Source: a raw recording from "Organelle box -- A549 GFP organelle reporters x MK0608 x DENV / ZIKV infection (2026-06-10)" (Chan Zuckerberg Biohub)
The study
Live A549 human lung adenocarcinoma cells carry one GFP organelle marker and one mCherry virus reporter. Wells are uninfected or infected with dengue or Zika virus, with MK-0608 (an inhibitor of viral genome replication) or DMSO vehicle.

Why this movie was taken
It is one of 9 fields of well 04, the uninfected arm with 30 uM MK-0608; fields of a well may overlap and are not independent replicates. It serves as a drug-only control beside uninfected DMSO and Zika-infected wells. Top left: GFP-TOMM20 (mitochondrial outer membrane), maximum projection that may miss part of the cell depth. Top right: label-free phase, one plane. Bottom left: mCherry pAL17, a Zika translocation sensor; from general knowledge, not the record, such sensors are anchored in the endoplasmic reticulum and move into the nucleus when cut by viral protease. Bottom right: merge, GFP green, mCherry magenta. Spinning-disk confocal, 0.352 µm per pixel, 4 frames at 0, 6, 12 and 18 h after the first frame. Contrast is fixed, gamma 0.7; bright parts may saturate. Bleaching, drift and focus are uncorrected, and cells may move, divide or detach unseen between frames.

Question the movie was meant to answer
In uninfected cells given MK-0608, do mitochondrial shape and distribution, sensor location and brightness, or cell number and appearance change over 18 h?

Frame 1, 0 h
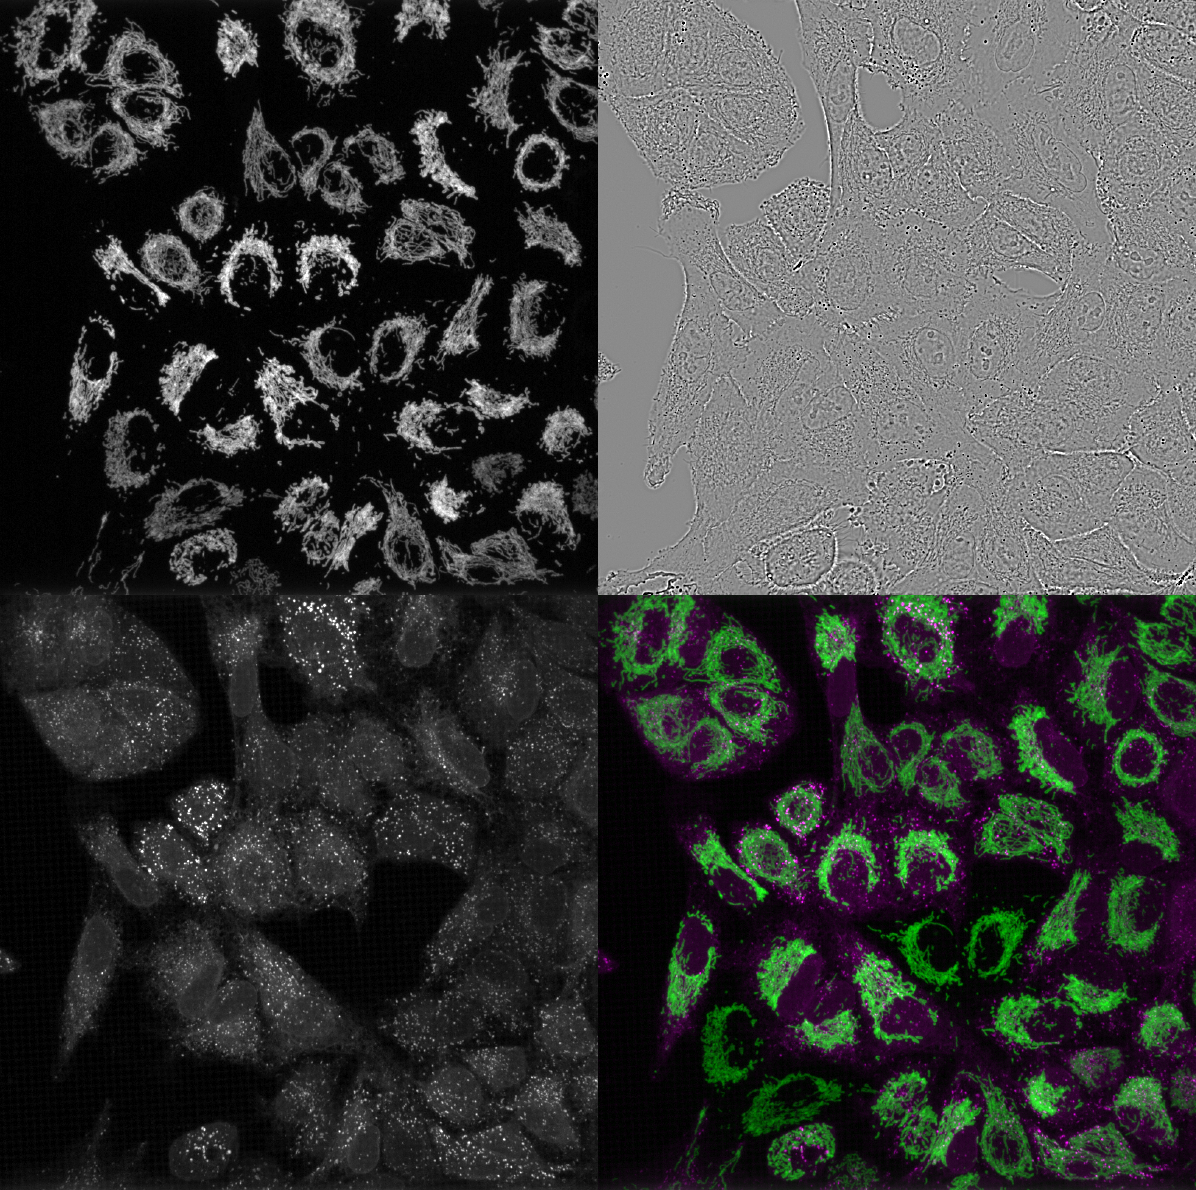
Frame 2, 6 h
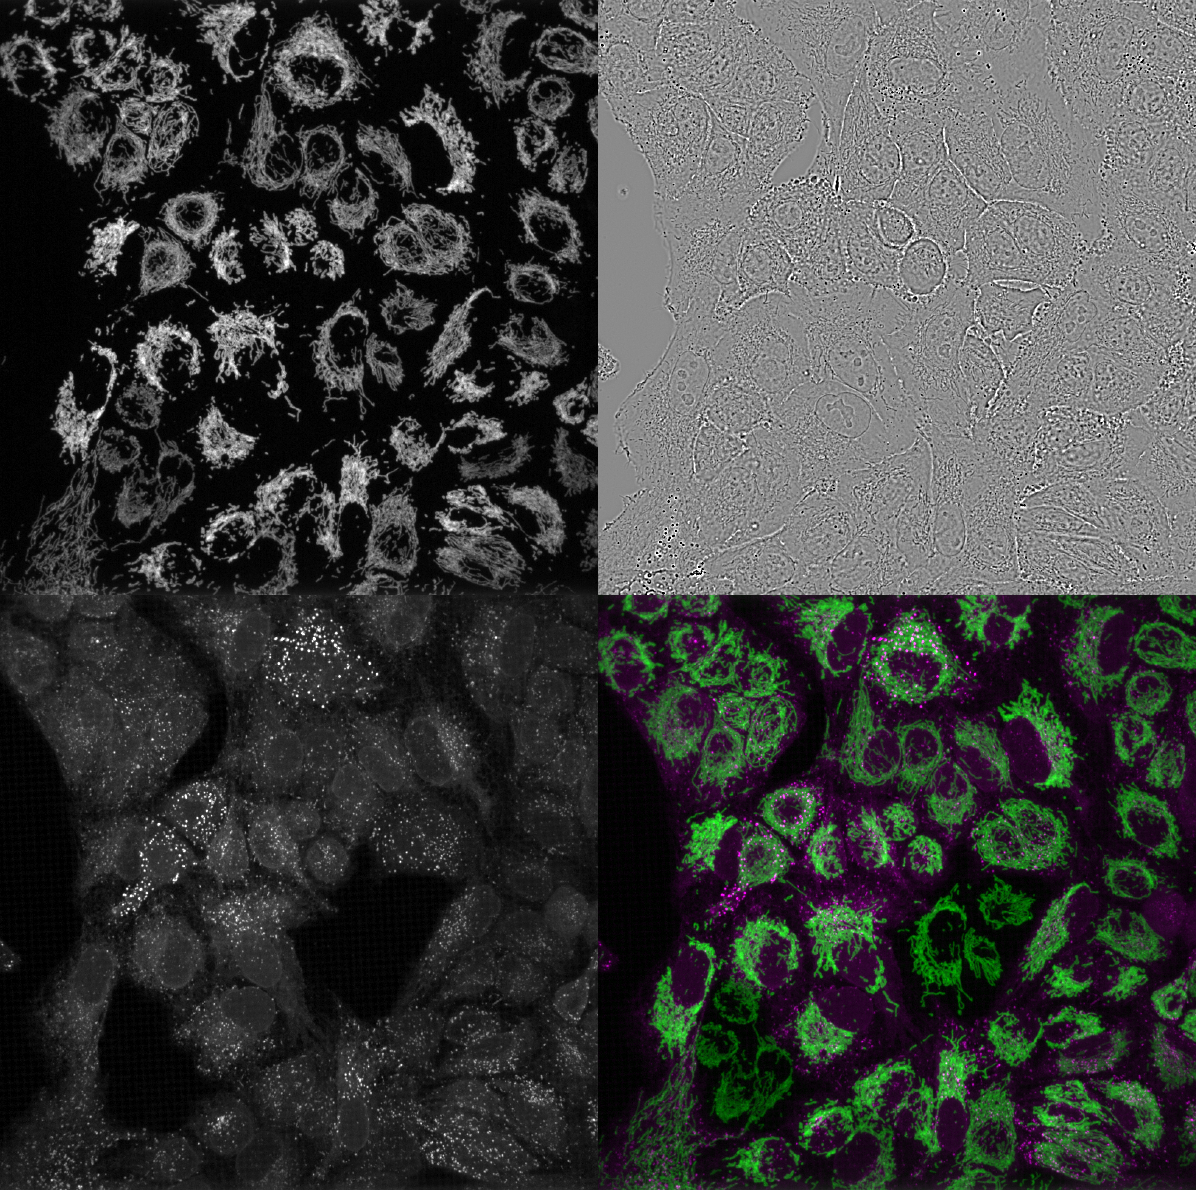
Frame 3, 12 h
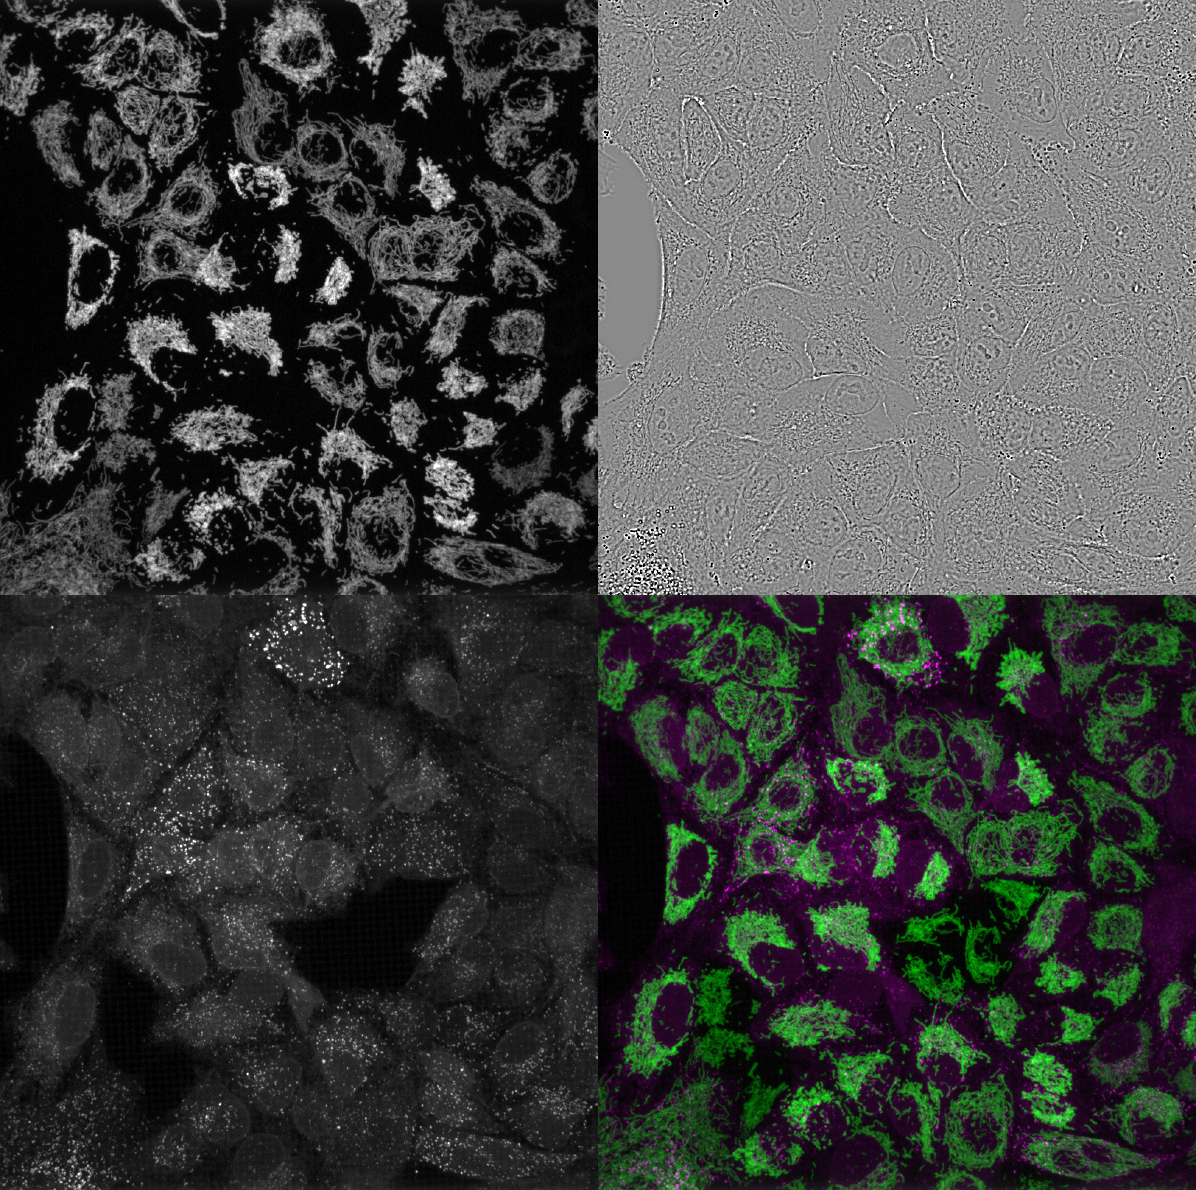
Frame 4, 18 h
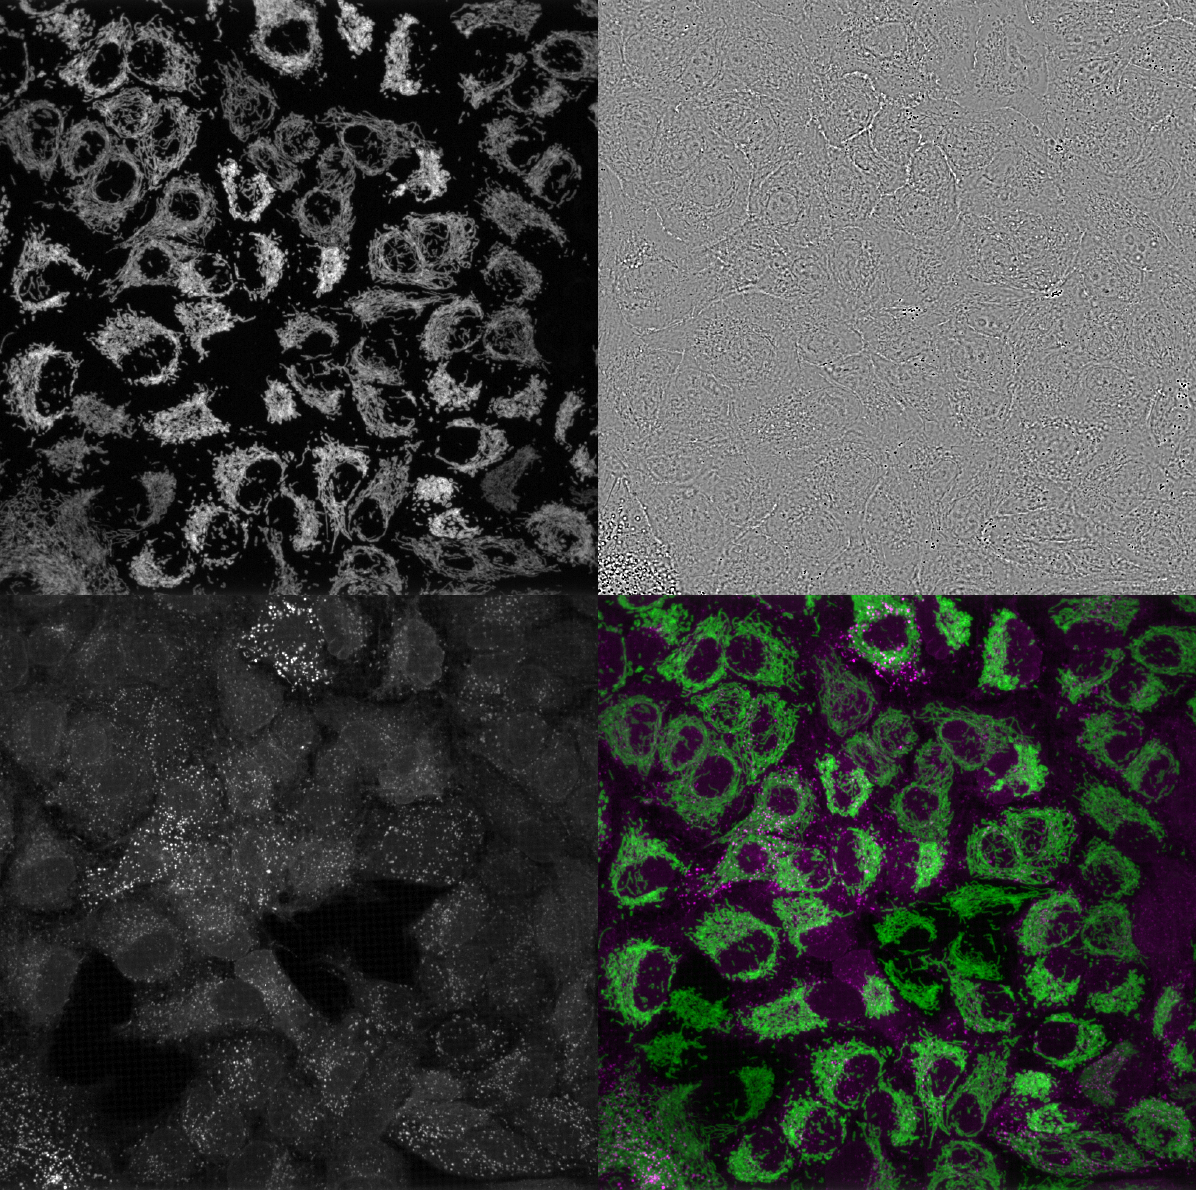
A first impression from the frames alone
Mitochondrial architecture appears to follow GFP-TOMM20 level. Seen: brightly labelled cells tend to hold dense caps or clumps of short pieces plus detached peripheral bits. Dimmer cells tend to hold complete rings or fans of long filaments, at every time point. The two bright caps at 0 h give way to four bright compact clusters, and bright compact cells remain in that area at 12 and 18 h. Established in general: TOMM20 is an import receptor, and excess outer-membrane protein can cluster or fragment mitochondria. Inference: the reporter dose may itself set shape and be inherited through division, which would be a larger source of variation than the drug. Alternatively, compaction stacks mitochondria in the maximum projection, so compact cells only look brighter.

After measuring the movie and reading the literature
Brightest TOMM20 cells rarely hold long mitochondria
Among 225 lung cells scored, only 2 of the 76 with the brightest tagged mitochondria held mainly long threads, against 34 of the other 149, but stacking of mitochondria in the flattened picture could make much of this difference, and whether the tag causes it is untested.

What would settle cause cannot be run here: 3D GFP per mitochondrial volume, untagged cells, or controlled expression. What follows is an association.

In uninfected A549 cells given MK-0608, the brightest GFP-TOMM20 cells tend to hold short pieces packed beside the nucleus, next to dimmer cells with rings and long threads. I scored 225 cells from seven frames of six movies after equalising brightness and noise; re-scoring rotated copies agreed (kappa 0.74 and 0.81). Long threads dominated in 2 of 76 brightest cells, 14 of 72 middle and 20 of 77 dim ones. The pooled correlation is -0.34, with tile-bootstrap limits -0.45 to -0.24, and no single movie carries it. All five other movies agree in direction, two of them significantly alone.

The reader's wording is too wide. Below the brightest third there is no detectable relation, many dim cells are also short, and brightness explains about a tenth of rank variance. Wrapping round the nucleus is not significantly related outside this movie. Filament coherence, a measure that followed the visible scores, did not follow brightness.

Could the maximum projection produce it? In large part, yes. Overlaying copies of filamentous cells raised brightness 1.17 to 1.32-fold, or 1.50 with an assumed light leak, against observed ratios of 1.13 to 1.68. Sparse, uncrowded ridges should escape stacking, and there the link weakens to -0.23 but stays above tile-level noise. In the other uninfected movies alone it is not significant, and the apparent step at the brightest third disappears: 21/76, 9/69 and 6/69 long. I therefore do not claim a threshold.

Does reporter dose cause it? Untested, with some evidence against. Total projected GFP is not higher in short-piece cells, although a projection under-counts stacks. The two bright caps (0.56, 0.58) were followed by four compact clusters at 0.37-0.43; compact cells in that area reached 0.50-0.65 at 12 h. If these are one lineage, which is inferred across six-hour gaps, compactness persisted while brightness fell. GFP also rises with mCherry, as thickness or general expression would give. Inheritance is not shown, and a comparison with drug effect is not possible with one well per uninfected arm.

The record gives no paper or tagging method. Untagged Tom20 is already brighter near the nucleus in projections (PMC8301041), and untagged A549 mitochondria are heterogeneous (PMC7993880). What remains new is a between-cell association in this reporter line. Practical advice, an inference: account for GFP brightness before comparing mitochondrial shape.

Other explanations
1) Reporter dose shortens or clusters mitochondria (about 20%). For: long cells 2/76 in the brightest third; sparse ridges brighter too; seen with and without drug. Against: no relation with total projected GFP; the step is not reproduced on sparse ridges (9/69 and 6/69 long in middle and top thirds); in the main movie the two caps (0.56, 0.58) were followed by four compact clusters at 0.37-0.43, above the frame median 0.32 but below its 90th percentile 0.45, then compact cells at 0.50-0.65 at 12 h, so compactness did not follow brightness (lineage inferred across 6 h gaps; one example).
2) Projection stacking and glare alone (about 20%). For: the simulation reaches most of the whole-cell ratios. Against: sparse-ridge difference; partial r -0.34 after skeleton-density adjustment; the compact 6 h clusters were not the brightest.
3) Short, fatter mitochondria look brighter at equal surface density (about 5%). Width proxy unrelated to F (-0.04) and brightness (-0.06), but pixels are coarse.
4) Scorer bias, chance or clonal patches (about 5%). Tile bootstrap and re-score argue against.
Inheritance: untested as lineage; nearest-neighbour brightness likeness in the main movie is not significant (r -0.02 to 0.28), but is up to 0.68 in DMSO fields, compatible with clonal patches.
Larger than the drug effect: not testable, one well per uninfected arm; scored DMSO fields had 23% and 3% long, drug fields 19% and 28%.

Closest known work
Nearest opened: PMC8301041 (passages): antibody-stained Tom20 in Vero cells is brighter in perinuclear than peripheral mitochondria, visible in confocal maximum projections in >99% of 414 cells. Same: Tom20 brightness varies with mitochondrial position without a tag. Left as new: the between-cell association with filament length in a TOMM20-GFP A549 line, a modest descriptive point.
PMC7993880 (opened): untagged A549 cells have markedly heterogeneous mitochondria, tubular and swollen in one cell. Differs: no GFP-level relation, different morphology.
PMC4402611 (opened): overexpressed tagged proteins can cause aberrant organelle morphology. Same principle; no TOMM20 dose-shape curve in the passages read.
PMC9707766 (opened): overexpressed mCherry-TOM20 localisation changes with ATP13A2; no dose-shape curve in the passages read.
PMC2778554 (not opened; abstract): expressing a tail-anchored DMPK isoform fragments and clusters mitochondria near the nucleus. Different protein.
PMC12330931 (not opened; abstract): TOMM20 overexpression and metabolism.

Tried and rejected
Automatic branch length, piece length/count and line persistence: poor agreement with visible shape; coherence agreed moderately but did not track brightness. Saturation: at most 0.1% of pixels. Haze, sharpness, mCherry, area and width adjusted for. Footprints of 140-450 square micrometres only: long 15, 8, 1 across thirds, so the pattern stays. Threshold reading: dropped, because sparse ridges do not show the step. Visibly merged cells excluded in the second set only.

